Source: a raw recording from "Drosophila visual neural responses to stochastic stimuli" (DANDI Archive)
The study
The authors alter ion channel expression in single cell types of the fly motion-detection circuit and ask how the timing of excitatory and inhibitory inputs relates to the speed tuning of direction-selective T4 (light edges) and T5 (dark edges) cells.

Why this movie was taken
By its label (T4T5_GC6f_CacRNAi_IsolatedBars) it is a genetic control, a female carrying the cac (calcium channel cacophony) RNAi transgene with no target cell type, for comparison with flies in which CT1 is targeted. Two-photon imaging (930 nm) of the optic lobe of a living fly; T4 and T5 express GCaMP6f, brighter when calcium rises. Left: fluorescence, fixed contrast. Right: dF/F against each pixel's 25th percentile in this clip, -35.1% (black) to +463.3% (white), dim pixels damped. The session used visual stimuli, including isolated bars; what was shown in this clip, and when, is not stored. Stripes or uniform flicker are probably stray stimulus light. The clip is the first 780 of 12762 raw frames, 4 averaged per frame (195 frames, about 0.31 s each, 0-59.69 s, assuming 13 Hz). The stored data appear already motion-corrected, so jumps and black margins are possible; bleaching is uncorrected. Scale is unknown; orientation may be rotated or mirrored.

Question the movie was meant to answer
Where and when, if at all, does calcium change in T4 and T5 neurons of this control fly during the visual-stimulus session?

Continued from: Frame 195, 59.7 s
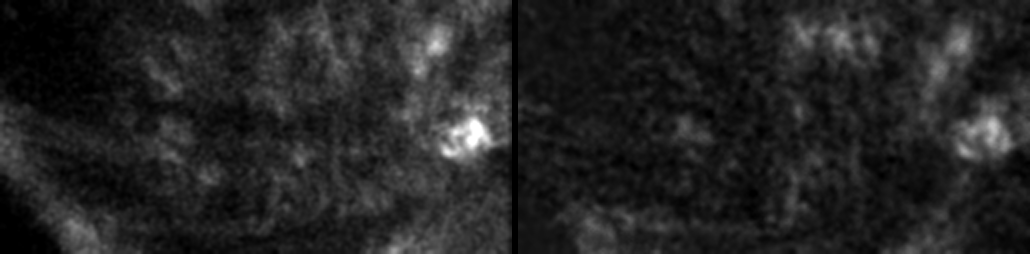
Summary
T4 and T5 compare excitation and inhibition from neighbouring points in space, so each responds best to light (T4) or dark (T5) edges moving one way. Calcium entry during depolarisation brightens GCaMP6f. Here the neurites were mostly quiet, with bouts of local activity. After about 8 s near rest, activity began at 8.6-11.7 s, and a wave then crossed the lower band at 12.0-13.2 s and collapsed by 13.8 s. A second, smaller wave took the same path and direction at 24.0-25.5 s. A response in both bands from 33.5 s led into a third wave at 34.8-36.0 s, which ran the opposite way through the gap-facing part of the band. One compact arbor stayed active at 37.2-40.0 s. A fourth wave at 46.8-48.0 s repeated the third one's path and direction. A strong two-band response from 57.5 s was still active when the clip ended. Wave sites led for about 0.3 s each and fell with a half-time near 0.2-0.3 s. Ordered, repeating recruitment is best explained by bars or edges crossing retinotopic neighbours.

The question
The movie answers most of it. It shows where and when calcium changes: in discrete arbors of the lower band, patches of the upper band, sites between them and at the edge of the imaged area, and the opposite tissue margin. The main responses are at 8.6-13.8, 24.0-25.8, 33.5-36.3, 37.2-40.0, 46.8-48.6 and 57.5-59.7 s, with rest between. The clearest frames are 12.0-13.2, 24.6-25.2, 34.8-35.7 and 46.8-47.7 s. The stimulus log is missing, but five other flies from the same kind of session, three controls and two with CT1 targeted, become active at nearly the same times. In the four whose waves were traced, two controls and both CT1 flies, the second and fourth waves run in opposite directions as they do here. Independent spontaneous firing would not line up like this, so the main responses are very probably visual. The data do not separate T4 from T5, or dendrites from axon terminals, with certainty. Strong sites reach the display ceiling, and focus changes still affect some thin processes and a lasting pair of bright spots. One control clip cannot test the effect of CT1.

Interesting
1. The first two waves run one way through the part of the lower band away from the gap, and the last two run the other way through the part facing it. Adjacent lobula plate layers carry opposite directions (PMC7069908), so this may be two such layers (high confidence in the reversal and the depth difference, moderate in the layers). Mapping each arbor's preferred direction against the stimulus log would test it.

2. Faint light in the tissue-free corner, probably stray from the screen, climbs during the first and third waves and falls during the second and fourth. The opposite margin fires strongly only in the first and third. Light edges driving T4 and dark edges driving T5 would fit, with the margin perhaps holding T4 dendrites (low to moderate confidence). Lines labelling T4 or T5 alone would separate them.

3. The same thin process, lower patch and upper-band positions open the responses at 8.6, 33.5 and 57.5 s, about 24.5 s apart, while one arbor held calcium high for about 2.5 s from 37.2 s, far longer than any wave site. A repeating stimulus cycle explains the first (high confidence in the recurrence); prolonged or repeated drive could explain the second (low confidence in cause). Trials in darkness and voltage imaging would test both.

